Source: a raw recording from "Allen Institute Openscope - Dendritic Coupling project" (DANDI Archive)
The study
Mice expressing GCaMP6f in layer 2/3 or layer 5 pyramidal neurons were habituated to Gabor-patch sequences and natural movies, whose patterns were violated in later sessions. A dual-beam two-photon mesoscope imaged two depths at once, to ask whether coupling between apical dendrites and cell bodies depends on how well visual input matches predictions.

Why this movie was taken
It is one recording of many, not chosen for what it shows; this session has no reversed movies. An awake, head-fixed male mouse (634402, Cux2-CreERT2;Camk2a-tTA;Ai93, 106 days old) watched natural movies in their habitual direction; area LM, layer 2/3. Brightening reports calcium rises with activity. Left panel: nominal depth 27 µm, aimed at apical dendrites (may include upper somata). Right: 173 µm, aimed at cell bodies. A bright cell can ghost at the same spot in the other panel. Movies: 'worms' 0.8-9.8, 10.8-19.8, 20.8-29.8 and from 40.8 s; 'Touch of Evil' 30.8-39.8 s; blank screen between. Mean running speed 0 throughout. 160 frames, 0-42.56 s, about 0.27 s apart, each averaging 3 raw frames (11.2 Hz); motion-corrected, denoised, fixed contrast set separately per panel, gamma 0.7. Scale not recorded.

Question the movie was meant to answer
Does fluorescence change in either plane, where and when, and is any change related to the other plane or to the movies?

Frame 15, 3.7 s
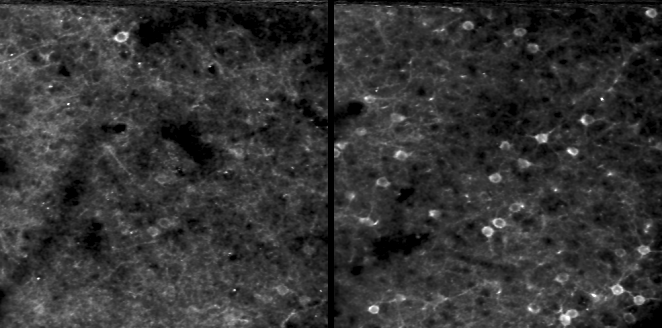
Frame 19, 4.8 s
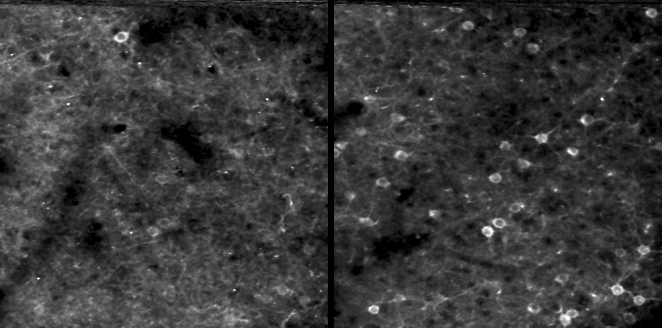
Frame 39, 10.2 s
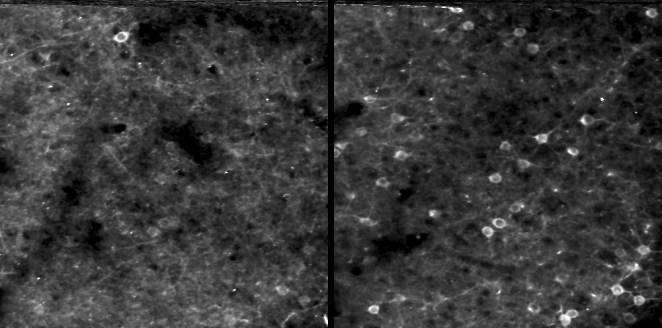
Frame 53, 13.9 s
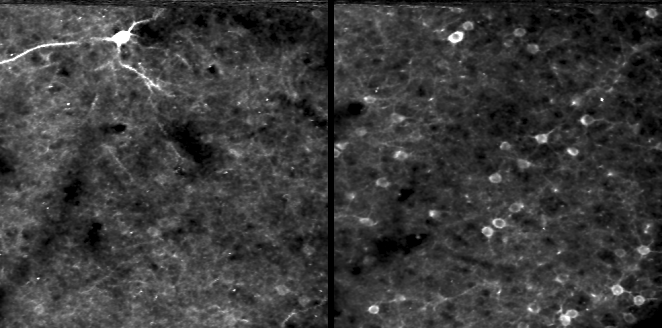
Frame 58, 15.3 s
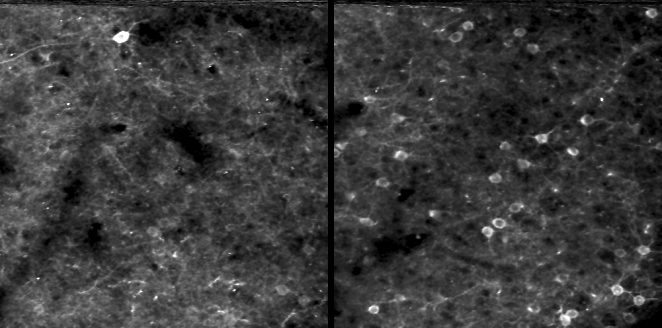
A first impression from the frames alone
Neurons and branches follow two trial patterns that cut across the listed movie titles. The frames show a shared order in the first 'worms', third 'worms' and 'Touch of Evil': elongated deep soma, lower-left cell of the central pair, upper-left shallow branch, process near the upper edge, then the lower-right process at offset. The second 'worms' lacks this order and the fourth lacks its early part; both instead show the upper soma climbing and bursting 1.8 s after onset. Identical clips should not divide this way if the title drives the cells. By inference, either an internal state selects between two response sequences, or the listed titles do not match what was shown. Summary correlations (0.42 for first against third, 0.16 and 0.21 for 'Touch of Evil') support the grouping. The fourth 'worms' is covered for under 2 s.

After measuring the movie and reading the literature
Neural responses disagree with the listed movie titles
In two of four movie-viewing recordings, from two mice, the same cells fired at the same moments (28 of 32 comparisons) in presentations listed as different movies, which may mean that some listed titles are wrong, but what was on the screen could not be checked.

What was on the screen could not be checked: no stimulus frames, photodiode, pupil or eye data were available. What follows is a measured grouping and an inferred cause.

A visual cell that prefers a moment of a film should fire whenever that moment is shown. In the first, third and fourth presentations, listed as worms, worms and Touch of Evil, the elongated deep soma peaks 1.9-2.0 s after onset, the lower-left pair cell from 3.2-3.6 s, a shallow branch near 5 s, an upper-edge process at 6.7-7.0 s and a lower-right process about 1 s after the film ends. Among units active in both trials of a pair, 6/6, 8/11 and 7/8 match in time. This survives random time shifts, hard merging of correlated units and permutation of unit identity. The second presentation, also listed as worms, has its own 12 active units but shares only one or two with each of the others, fewer than expected. The right plane alone shows the grouping for all three pairs, the left for two of three. Motion and duplicated frames do not explain it; three-frame averaging only limits timing to about 0.3 s. The excerpt allows five trials, the last cut to under 2 s. The second pattern rests on one upper soma.

One of three other movie recordings repeats the conflict. In 15984964, listed T F F T W, trials 1, 3 and 4 match 6/6, 5/6 and 7/7. The picture is not clean: trial 3, listed flower, also shares two units with the other flower trial (2/2), which a simple label error does not predict. The remaining two recordings show no clear grouping, and two Gabor controls show none. Pooled, same-title pairs match 17/24 and different-title pairs 42/92, so titles carry some information; most of the different-title matches (28 of 42) come from the 1-3-4 sets, chosen after seeing the data.

One sequence for different films, and almost none in common for identical films, is hard to attribute to arousal, since natural-movie responses are known as precisely timed episodes (PMC8397750) that persist across pupil and running state (PMC10619982). I infer, at about 0.72, that some listed titles in these two recordings are wrong. State (0.12) and gaze (0.07) remain open. A constant one- or two-trial slip is contradicted, a larger one is untestable, and where an error would arise is unknown.

If so, the biology is ordinary, and the lesson is practical: before analysing this set by title, group all trials of a session by response and compare with the saved stimulus frames. No paper reporting this was found.

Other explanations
1) Internal state selects the sequence and titles are right (about 0.12). For: pupil and face are unseen; the mixed trial 3F in 15984964 would fit. Against: different films would have to evoke one sequence at the same lags, and identical films almost none, in two mice. Needs pupil and face data; not testable here.
2) Gaze or shared film features (about 0.07): the animal looks elsewhere in trial 2, and two films share features. Explains a missing trial better than matching across films. Needs eye position and stimulus frames; not testable here.
3) Time since onset, common to all films (about 0.04). Against: the order is absent in trial 2 at the same lags, and unit-identity permutation rejects shared event times alone.
4) Chance and single-cell failures (about 0.04). Against: the three nulls above. For: 14/60 matches elsewhere, most units fail to recur, and pairs were selected post hoc.
5) Crosstalk, motion, duplicated frames or denoising (about 0.01). Right plane alone shows it; Gabor controls are null.

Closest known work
PMC8397750 (opened, passages), nearest: mouse V1 cells answer a repeated natural movie in short, precisely timed episodes with variable gain. Same: sparse movie-timed episodes. Differs: V1, one known clip, no conflict with titles. What is left as new: only the disagreement between responses and listed titles in two recordings, which is a data-quality matter if labels are the cause.
PMC10619982 (opened, passages): movie-fields in visual neurons persist in immobile mice and at high or low pupil size. Differs: electrophysiology, one movie, no label conflict.
PMC10192216 (opened, passages): soma and dendrite dataset, Cux2 mice, earlier project; Gabor and flow stimuli.
PMC10860604 (abstract only): pattern-violation responses over days; does not bear on titles.
PMC9481246 (abstract only): behavioural variability and drift; a lead for the state rival only.

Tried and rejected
- Identifying the clip from monitor light leak: dark-pixel trial correlations follow neither titles nor neural groups consistently (main 1-3 0.67/0.63 but 1-4 0.16/0.03), so they give no support to either.
- Fixing titles from the same mouse's later session: several cells re-found (match 0.78-0.93), two poorly (0.42, 0.50); none kept an unambiguous response time. The elongated soma fired about 8.1 s into trials listed T and F there, so the first pattern was not seen again in this mouse.
- Constant one- or two-trial title shift: contradicted.
- A second stereotyped pattern: rests on one cell and under 2 s.
- Weak zero-lag grid correlations, such as 2-5 in all four movie recordings: may be general onset responses, so the event test omits the first 1.2 s.
- My first draft said the other 'flower' in 15984964 does not join the group; 2F-3F matches 2/2, so this was withdrawn and the probability lowered.

